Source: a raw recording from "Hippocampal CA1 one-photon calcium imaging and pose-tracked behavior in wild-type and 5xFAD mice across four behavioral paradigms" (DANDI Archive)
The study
The collection covers wild-type and 5xFAD mice in open-field and contextual fear paradigms, some given saline or MK-801, for asking how CA1 cells represent place, movement, objects and context. This is one recording of many, not chosen for what it shows.

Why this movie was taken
Wild-type male H08, 6 months old, freely moving in a 44 x 44 cm arena with four fixed objects, day 4 of 4. Dorsal CA1 is filmed through a GRIN lens with a head-mounted miniscope; GCaMP6s brightens as calcium rises in active neurons. Left: fluorescence, fixed contrast. Right: local dF/F above each pixel's 30th percentile in this clip, diffuse background subtracted, black 0 to white +8.7%; field-wide changes show only on the left. The clip is 59.43 s from 216 s into the session, 178 frames of 10 averaged raw frames (about 0.33 s each), 2.22 µm per pixel. It uses the authors' motion-corrected, lossily compressed video; no bleaching correction. Behaviour is not shown: the mouse is scored in a corner until 54.7 s, by the wall until 57.5 s, then in a corner; mean speed is 0-1 cm/s until about 52 s, then 3-9 cm/s. Rearing: 2.8-3.9, 10.7-16.4, 20.6-21.5, 25.5-26.9 s. Motionless: 21.4-25.5, 35.7-37.1, 41.9-43.0, 47.0-48.1 s.

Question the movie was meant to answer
Where and when does local fluorescence change in the CA1 field, and does it vary with the mouse's movement, rearing or position?

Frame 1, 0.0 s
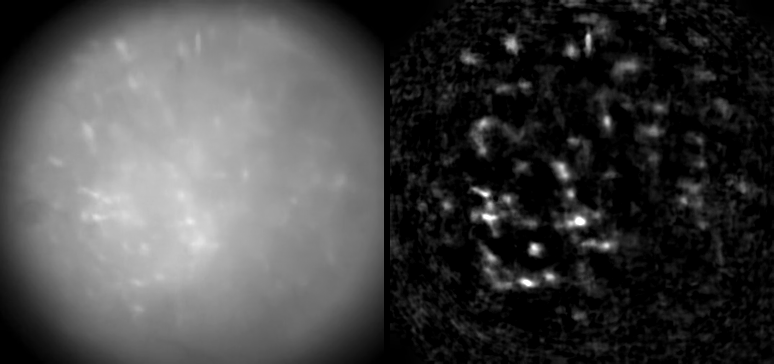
The system is the cell population of dorsal CA1, the hippocampus's main output layer. Its pyramidal neurons integrate input from CA3 and entorhinal cortex, held in check by local interneurons. When a cell fires, especially in bursts, calcium enters through voltage-gated channels and GCaMP6s brightens, then fades over a second or more, so each spot reports recent firing rather than single spikes. The ubiquitous CAG promoter used here can also label interneurons and astrocytes [PMC12536318], so not every spot need be a pyramidal cell. In other recordings, CA1 place cells fire at particular locations during movement, while during rest groups reactivate briefly in sharp-wave ripples. This clip tests whether local activity follows a mouse that mostly stays in one corner, rears several times, then moves off near the end.

At the start, with the mouse nearly still in its corner, a sparse, scattered subset of sites is above its own baseline, most strongly in a cluster on one side of the field, while most of the tissue stays near baseline. Compact spots are probably active somata blurred by scatter. The streaks and arcs could be dendrites or neighbouring cells merging, though residual brain motion at vessel edges could imitate them. The raw haze is probably largely out-of-focus neuropil and deeper cells. One frame cannot show whether these sites are rising or decaying, or whether they encode the corner.

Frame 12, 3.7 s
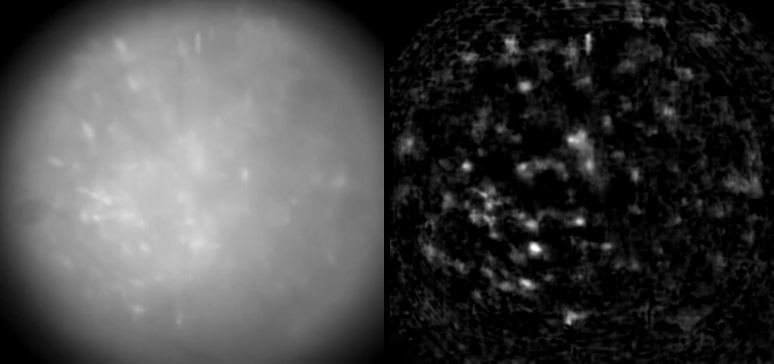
The CA1 cells active at the start are mostly winding down while a few others take over, so local activity turns over cell by cell. The arc and the bright spots in the initial cluster fade gradually over about three seconds, which fits calcium being cleared and GCaMP6s unbinding after earlier firing, so many of these sites were already past their peak at 0 s. A separate site beyond the cluster's lower edge switches on by 0.7 s, is strongest at about 1.3 to 2.4 s and then dims: a fast rise and slower fall typical of a burst. One compact spot, probably a soma, stays bright throughout, suggesting repeated firing.

Behind these sites the diffuse fluorescence climbs about 5% between 1.7 and 3.7 s. It starts before the rear scored at 2.8 s, so that rear cannot have set it off; neuropil and out-of-focus cells are one possible source. A broader patch in the central field emerges from 3.0 s and is clear at 3.7 s, during the rear. It could be neuropil or deeper cells recruited then, but its soft, elongated shape also fits a small focal shift as the head lifts. One rear cannot establish tuning.

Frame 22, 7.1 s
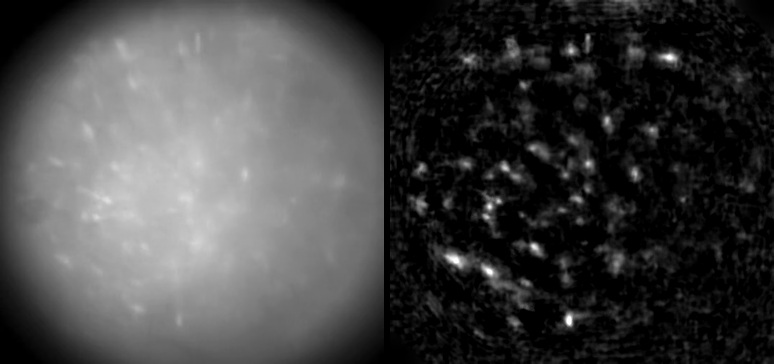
A new group of CA1 cells becomes active while the mouse stays nearly still in its corner, starting about a second after the rear ended at 3.9 s. A change of place cannot explain this recruitment, but an after-effect of the rear could. Diffuse fluorescence, already climbing, peaks at 4.4 to 4.7 s and then falls back through 7.1 s. Beyond the initial cluster, toward the field's edge, a band switches on between 4.7 and 5.4 s. Its outer end leads and a second compact peak strengthens by 6.4 s, which suggests neighbouring cells firing slightly out of step. Both are still bright at 7.1 s, longer than a single brief burst would probably last. Sites along the opposite edge rise from about 4.7 s, and one stays bright. Such near-synchrony could reflect shared input, perhaps a rest-related population event, but a small tissue shift could also brighten distant edges together.

The central patch outlasts the rear, resolves into a chain of spots and then dims, favouring several cells over a focal shift limited to the rear. The persistent soma stays active, and a site near the lower edge brightens sharply at 7.1 s.

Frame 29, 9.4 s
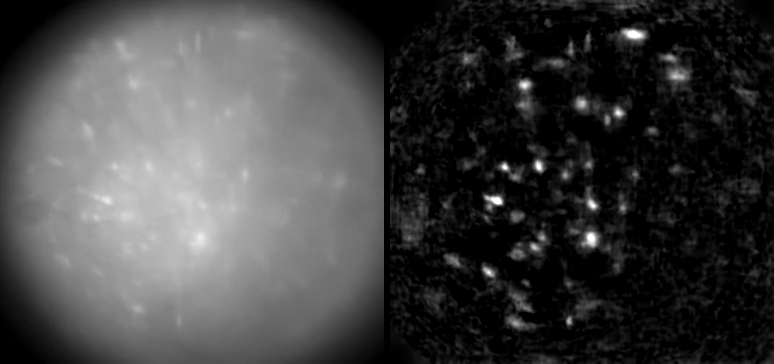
CA1 activity passes to another set of cells while the mouse is still in its corner with no rear scored, so the active ensemble keeps changing without an obvious behavioural trigger. The edge band winds down from its outer end, while its second peak outlasts it. This supports at least two separate sources, probably neighbouring cells. The lower-edge site holds for about a second and then fades.

New recruitment is staggered. A close pair in the initial cluster brightens by 7.4 s; one partner then fades while the other persists, again suggesting two cells. A site in the upper central field follows by 7.7 s and stays active. From 8.7 to 9.4 s, scattered sites switch on, ending with a compact central source, probably a soma, bright enough to stand out in raw fluorescence. Old sites dim in place as new ones rise at different times, which argues against one tissue shift. This late group precedes the 10.7 s rear by over a second; a preparatory role is only a guess.

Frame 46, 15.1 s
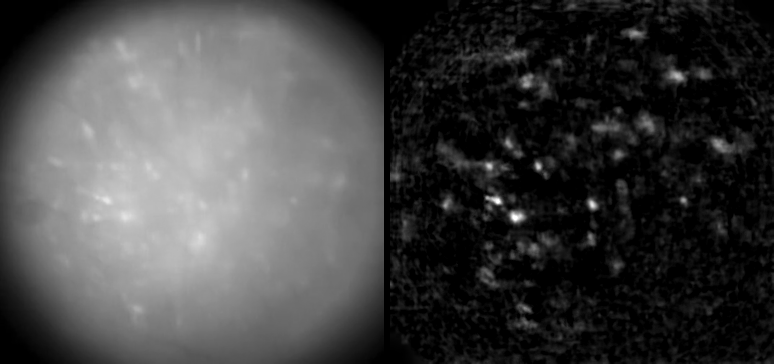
The CA1 population does not rise as a whole when the mouse rears at 10.7 s. Most of the group recruited before the rear winds down, and a smaller, different set takes over. The compact central source is already dimmer at 10.4 s and fades over several seconds, slower than a single brief burst would suggest, so some firing probably continued. The upper central pair and the site near the upper edge also decline.

Within the initial cluster, one probable soma switches on between 11.4 and 12.1 s, about a second into the rear, and also stands out in raw fluorescence. It dims by 14.1 s and brightens again at 15.1 s, which suggests two bouts of firing. A neighbour shows a similar dip and partial recovery, as does a central site, perhaps through shared input.

Softer patches and a central streak emerge from about 12 s, with more by 15.1 s. They could be neuropil or deeper cells, but a small focal shift during rearing could also produce them, so rearing tuning remains unproven.

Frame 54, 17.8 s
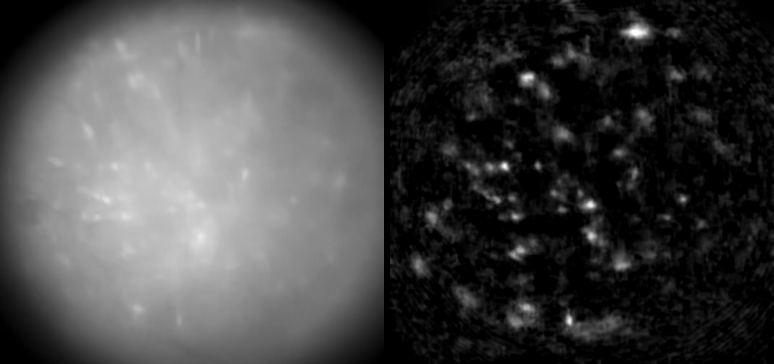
CA1 activity turns over again as the rear ends at 16.4 s, with cells switching on both before and after that moment, so no single local response marks the landing. Diffuse fluorescence does change: it climbs about 5% from 14.8 s, during the rear, peaks at 17.1 to 17.5 s and then begins to ease. Neuropil or out-of-focus cells could produce this, as could a small focus or blood-volume change. The probable soma that had rebounded at 15.1 s winds down along with its neighbour, while other cells in and just below the initial cluster take over. One source rises beside an already active site by 16.1 s; both are visible as separate spots by 17.5 s, so they are probably two cells. Below them, another source peaks at 16.5 to 16.8 s and then dims, as expected after a short burst.

Later recruitment is more peripheral. A compact lower-edge source appears at 16.8 s, and a site near the opposite edge builds steadily to 17.8 s, suggesting sustained firing. The central streak develops a compact focus at 16.1 s that soon fades, which favours a cell within it over focal shift alone. Softer patches near the edges could still be neuropil or slight tissue movement as the mouse comes down.

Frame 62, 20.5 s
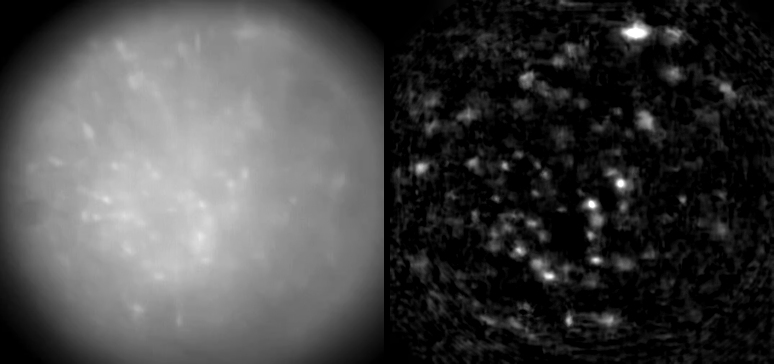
CA1 recruits another staggered set of cells between rears, with the mouse still in its corner. Much of this begins over a second before the rear scored at 20.6 s, so that rear cannot have triggered it. A compact site at the field's edge beyond the initial cluster appears by 19.1 s, peaks near 19.5 s and then dims, consistent with a short burst.

Below the cluster, one source rises from 18.8 s, then a neighbour farther out lights up by 20.1 s and is the brighter of the two at 20.5 s. Both remain visible, which favours two cells firing in succession over one drifting spot. In the centre, a probable soma strengthens to about 20.1 s, and another switches on nearby by 20.1 s, also showing in raw fluorescence.

Meanwhile the cluster's upper row and the lower-edge patches fade, while the upper-edge site stays bright throughout, supporting sustained firing. Faint rim streaks at 20.5 s may reflect slight brain motion, making weak changes there unreliable.

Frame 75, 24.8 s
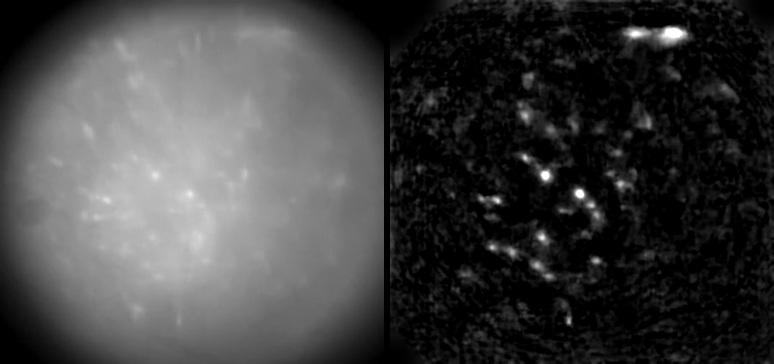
CA1 keeps recruiting new cells after the mouse stops moving, so immobility from 21.4 s does not silence this field. One probable soma in the initial cluster brightens by 21.2 s, during the brief rear, then dims, but later sites join with the animal still. A central soma, faint at 21.8 s, is bright by 22.8 s beside the older source, which stays visible in place, so this is a new cell rather than tissue shift. A second soma, between it and the initial cluster, brightens by 23.5 s. Both remain strong at 24.8 s and show in raw fluorescence, suggesting repeated firing.

Below the cluster, a pair peaks near 23.5 s and wanes, and another compact source rises by 24.8 s. At the upper edge, a partner source gradually overtakes the long-active one. Sharp-wave ripples could drive some of this resting activity, but onsets spread over seconds do not fit a single ripple, and no electrical recording is shown here.

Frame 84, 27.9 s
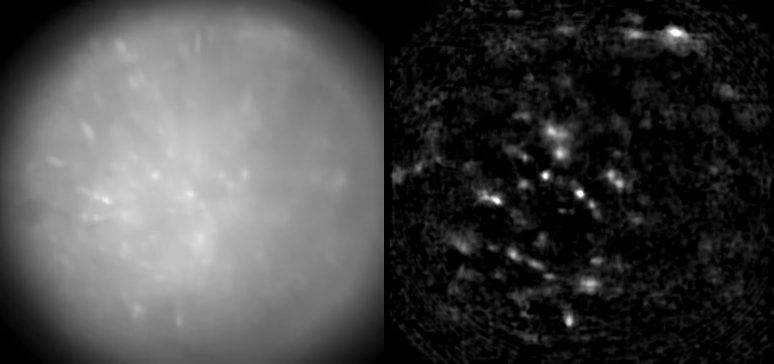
CA1 again changes which cells are active across a rear, this time the one scored from 25.5 to 26.9 s. Local sites show no shared rise at its start or end, but diffuse fluorescence brightens across the field: from its lowest level at the end of the motionless bout it rises about 7% between 25.2 and 27.5 s and stays up. Neuropil and out-of-focus cells engaged as the mouse stirs could do this, though a focus or blood-volume change could too. The two bright somata recruited during immobility weaken slowly but stay visible throughout, so rearing does not abruptly silence them. Their slow decline fits firing that tapers off while calcium clears. The source below the initial cluster, already rising before the rear, is strongest at 25.2 to 25.9 s, then fades.

A soft patch farther down emerges by 26.2 s and outlasts the rear, making a focal shift limited to the rear less likely; out-of-focus cells or neuropil could produce it. In the upper centre, one source is visible by 26.9 s and a second joins by 27.5 s, suggesting neighbouring cells firing in succession. At 27.9 s, a cluster site and a lower-edge site brighten again, probably from renewed firing. At the upper edge, one partner fades while the other persists, supporting separate sources.

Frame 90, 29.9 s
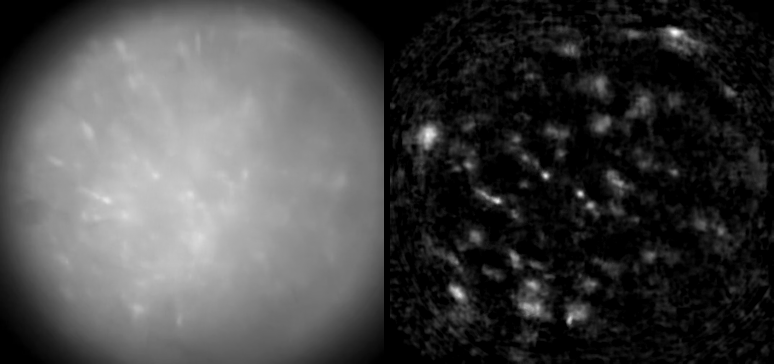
CA1 recruits scattered cells across much of the field, with the mouse in its corner and no rear scored. Spatially this is broad, but the number of sites switching on within a second is no larger than in several earlier handovers, so it does not stand out as a population burst. First, two sites next to the rebounding one in the initial cluster brighten at 28.2 s. All three then fade over more than a second, fitting a brief shared burst.

From 29.2 s, scattered patches emerge near the edge above the cluster, in the lower field, in the upper centre and on the far side. Many strengthen through 29.9 s, and a broader patch joins the fading compact lower-edge source. Common input is possible, perhaps a rest-related event such as a ripple, though no electrical recording can confirm it and the timing alone is not unusual for this field. Diffuse fluorescence meanwhile stays at the raised level reached after the last rear. The central somata dim but stay in place, which argues against a sideways shift. The new patches are mostly soft, however, so a small focus change remains possible; if they decay at different rates, separate cells become more likely.

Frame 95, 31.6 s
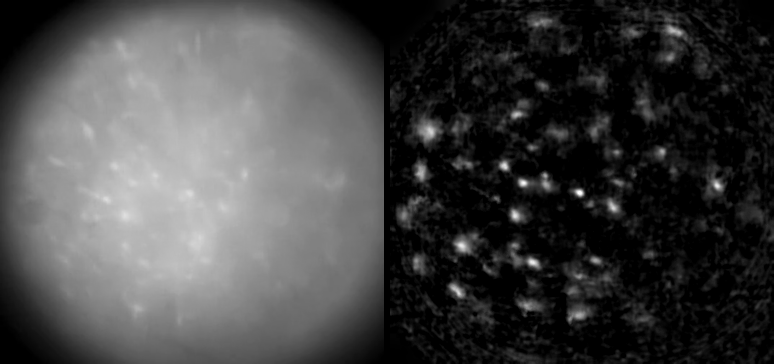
CA1 follows the synchronous recruitment with a second wave of compact, probably somatic sources, again with no rear or change of place. One of the central sources leads, brightening sharply by 30.6 s while its close neighbour dims. A pair between it and the initial cluster switches on by 30.9 s, then a soma below that pair and a source below the cluster rise by 31.2 s. By 31.6 s others have joined in the centre and on the far side, and several show in raw fluorescence. Onsets spread over about a second suggest a loosely coordinated run of firing, perhaps several population events, rather than one ripple, though this frame rate would miss fine timing.

The earlier group decays unevenly: the cluster streak and several soft patches fade, one upper patch peaks near 30.9 s, and lower patches dim slowly. This favours separate cells over a single focus change, although the softest patches remain ambiguous. Persistent sources near the field's edge stay in place, arguing against sideways movement.

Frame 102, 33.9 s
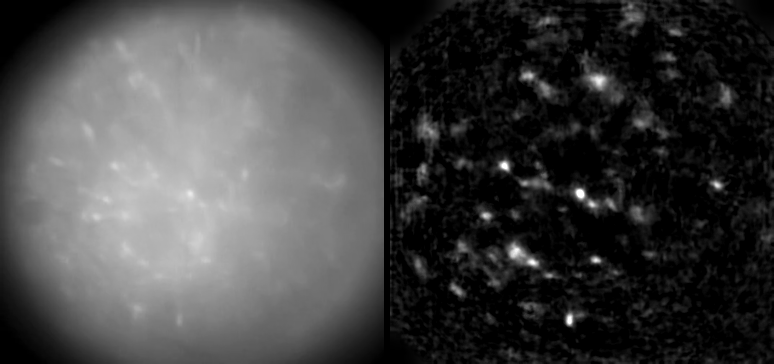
CA1 moves from the second wave into another round of recruitment, with the mouse still in its corner and no rear scored. Much of that wave decays first: both members of the pair between the cluster and the centre and the soma below it dim progressively to 33.9 s, as expected when firing stops and calcium clears. The leading central source instead dims to about 32.6 s, then brightens sharply from 33.2 s and stands out in raw fluorescence, suggesting a second burst. A third source beside the pair, on the side toward the cluster, had joined at 31.2 to 31.6 s; it dips and rebounds over the same period while the pair does not, so it is probably a separate cell. Below the cluster, one source peaks near 32.2 s, and its neighbour overtakes it by 33.6 s, favouring two cells.

Around 33.2 s, upper-central patches and a compact lower-edge source also become clear. Near-coincidence across the field could reflect shared input, perhaps another rest-related event. The central sources stay in place, arguing against sideways shift, but slight focus change could contribute to the softer upper patches.

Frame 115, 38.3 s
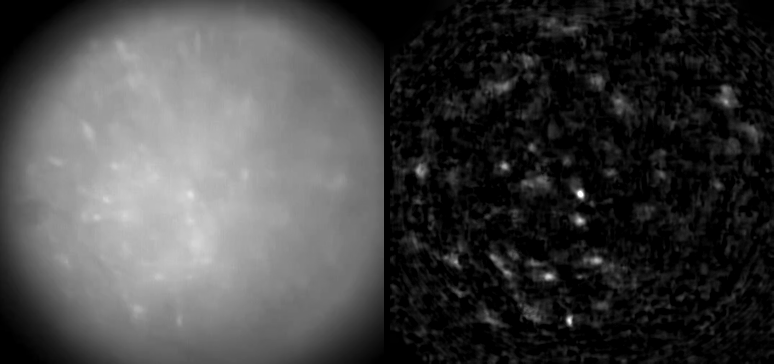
CA1 enters a quieter stretch: most cells of the 33 s round wind down, with only a few replacements. The decline is already visible by 34.6 s, before the immobility scored from 35.7 to 37.1 s, so stopping did not trigger it. The rebounding source between cluster and centre holds until about 36.3 s and then fades, the upper-central patch fades over several seconds, and the sources below the cluster dim unevenly. This fits firing that tapers off at a different time in each cell.

The leading central soma stays bright throughout, probably through repeated firing, while its flanking neighbour fades and another source beside it appears briefly around 35.3 to 36.3 s. Around the immobility, a far-side patch strengthens by 36.3 s, and the lower-edge source, nearly gone then, rebounds by 36.9 s, suggesting a new burst. By 38.3 s, a compact source just below the central soma and another below the cluster have brightened. The central soma holds its place, so these are probably separate cells. The local lull is not total quiet, because diffuse fluorescence steps up about 4% from 37.6 to 38.3 s. Faint curved streaks near the rim may reflect slight motion.

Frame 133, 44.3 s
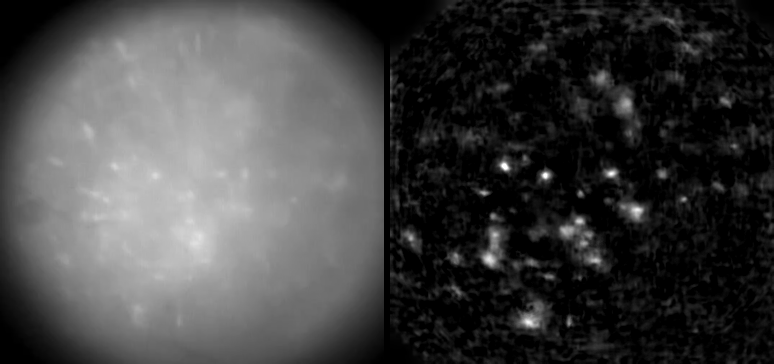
CA1 leaves its quiet stretch with another widely distributed recruitment, the mouse still in its corner with no rear scored. By 39.6 s, sources are up in the upper centre, on the far side, around the central soma and below the cluster, and about twenty switch on within a second, one of the most coordinated onsets of the resting period. This precedes the immobility scored from 41.9 to 43.0 s, so stopping did not trigger it. Shared input is plausible, though a small focus change could add to the softer patches. The long-active central soma dims but holds its place, arguing against sideways shift.

Many of these sites weaken by 41.3 s, while two outlast them. The probable soma between cluster and centre brightens again at 41.6 s, just before the mouse is scored motionless, and stays near its peak through the immobility, standing out in raw fluorescence; further firing is likely. A central source stays bright as well. The lower-edge source, nearly gone at 40.3 s, rebounds by 41.3 s and fades by 44.3 s, fitting a separate burst.

Recruitment continues around the end of immobility: an elongated cluster source is bright at 43.0 to 43.3 s but soon dims, then a cluster soma and a broad lower patch, perhaps several cells or neuropil, are bright by 44.3 s.

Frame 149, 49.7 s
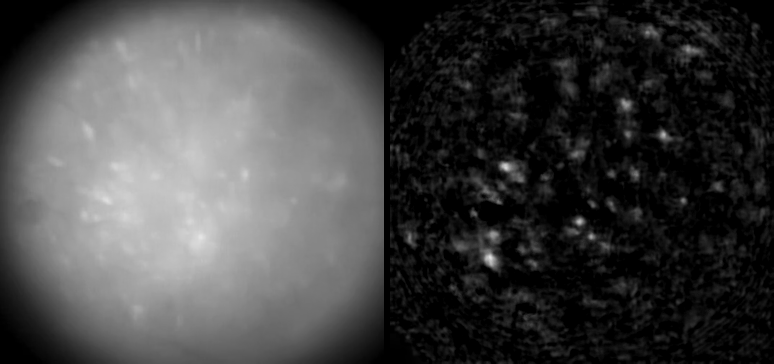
CA1 moves through two more handovers, and then its local sites quieten, with the mouse still in its corner and no rear scored. The broad lower patch fades first. In the centre, one probable soma brightens by 44.7 to 45.3 s and two neighbours join by 46.0 to 47.0 s as separate points, suggesting nearby cells firing in succession. Many other sites dim by 47.0 s, as the scored immobility begins, so stopping cannot explain that decline.

During immobility, a different set is bright by 47.7 to 48.0 s: an elongated cluster source that also shows in raw fluorescence, a rebounding source below the cluster, and a compact far-side soma that was not evident at 47.0 s. Their common timing could reflect shared input, perhaps another rest-related event. The central sources hold their places, arguing against sideways shift.

Most of these dim over the next one to two seconds, as calcium clears, while the diffuse fluorescence drifts up about 4% from 47.7 to 49.7 s, so haze and compact sites do not move together. By 49.7 s the cluster soma rebounds, with a softer flank that may be a neighbouring cell. Rim streaks suggest slight motion, so faint changes near the edge are unreliable.

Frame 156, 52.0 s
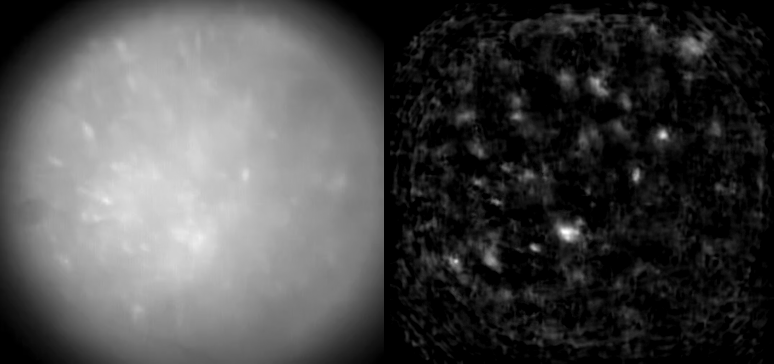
CA1 recruits a new set of cells before the mouse starts to move faster, with the animal still in its corner and no rear scored. A source in the lower centre leads: it emerges at 50.0 s beside an already active compact soma, is intense by 50.4 s and stays bright to 52.0 s, while its neighbour dims in place. This fits a second cell, or a tight group, rising on a strong burst and then firing on.

By 51.0 s a wider group is up: an upper-central pair, a far-side soma that brightens again and holds, and a source beyond the cluster's lower edge. Meanwhile the cluster soma fades, and the source below it dims slowly. Shared input is plausible, and because speed rises only at about 52 s, a link to movement preparation is only a guess.

At the very end the whole field begins to brighten: diffuse fluorescence, about 3% above its 47 to 50 s level at 51.4 s, is 10% above it by 52.0 s, as the mouse sets off. Many new patches are soft while several fine central points vanish, and rim arcs appear by 52.0 s, so slight focus change or brain motion may contribute to the local changes.

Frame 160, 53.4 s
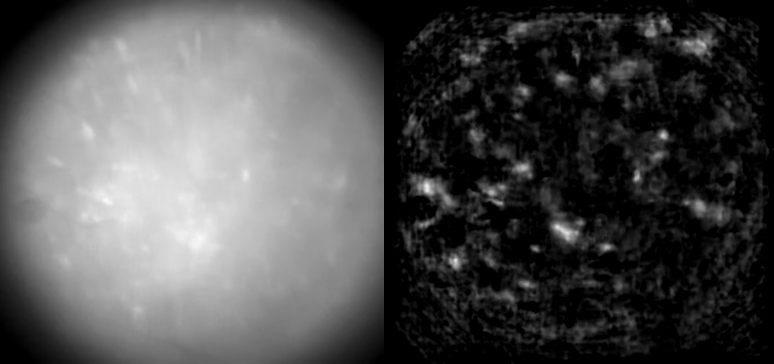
CA1 brightens as a whole as the mouse starts to move faster, still scored in its corner: diffuse fluorescence, about 10% up at 52.0 s, is about 17% above its resting level by 53.4 s, everywhere in the field. This is the largest change so far and begins with locomotion. Neuropil and many out-of-focus cells driven by movement-related input could produce it; most parvalbumin and somatostatin interneurons in CA1-3 raise their activity with running speed [PMC10808551] and may be labelled here. Extra blood would by itself darken green fluorescence [PMC11177117], so it is a poor explanation, while a focus change remains possible.

Over this haze the local set turns over. Few compact sites change at 52.4 s. By 52.7 to 53.1 s, a site in the initial cluster and a soft far-side pair emerge, and the source beyond the cluster's lower edge strengthens. Upper-edge patches follow by 53.1 s, and a compact source between cluster and centre is clear at 53.4 s. The lower-central source stays bright, suggesting continued firing, while the far-side soma dims and one upper-central partner weakens. These opposing changes favour separate cells. The patch at the edge beside the cluster is less certain: it borders a dark, vessel-like area with a bright rim, so brain motion could contribute. One movement onset cannot establish tuning.

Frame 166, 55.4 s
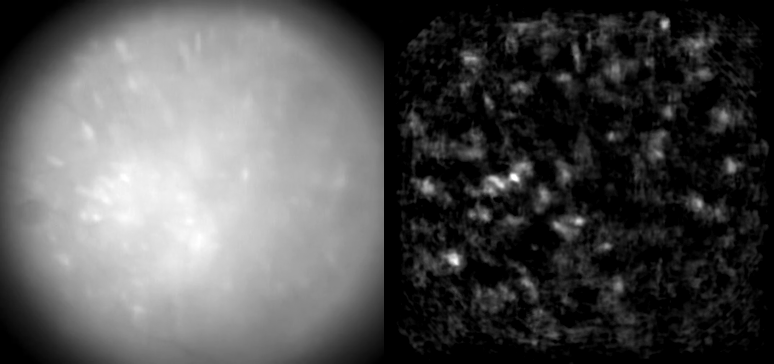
CA1 concentrates its strongest local activity in the initial cluster as the mouse moves from the corner toward the wall, while the diffuse brightening continues, from about 17 to 22% above the resting level apart from a brief dip at 54.4 s. A probable soma in the cluster switches on by 54.1 s, peaks around 54.4 to 54.7 s and is still bright at 55.4 s, suggesting repeated firing. A structured patch beside it, probably several cells, strengthens alongside it, and both show in raw fluorescence. Both rise before the corner-to-wall change scored at 54.7 s, so that crossing did not trigger them. Place-related firing remains possible because the mouse is already moving and the zone boundary is arbitrary, but one pass cannot establish it.

The lower-central source dims as a compact point on its flank appears by 54.4 s and persists, favouring a second cell. The source beyond the cluster's lower edge rebounds from 54.7 s, and two far-side sites join from about 54.1 s. The upper-edge patches weaken by 54.4 s. The bright rim by the vessel-like area disappears at the same moment as the brief dip in haze, supporting a small brain movement there, while the adjoining patch fades more slowly, leaving a cellular contribution possible.

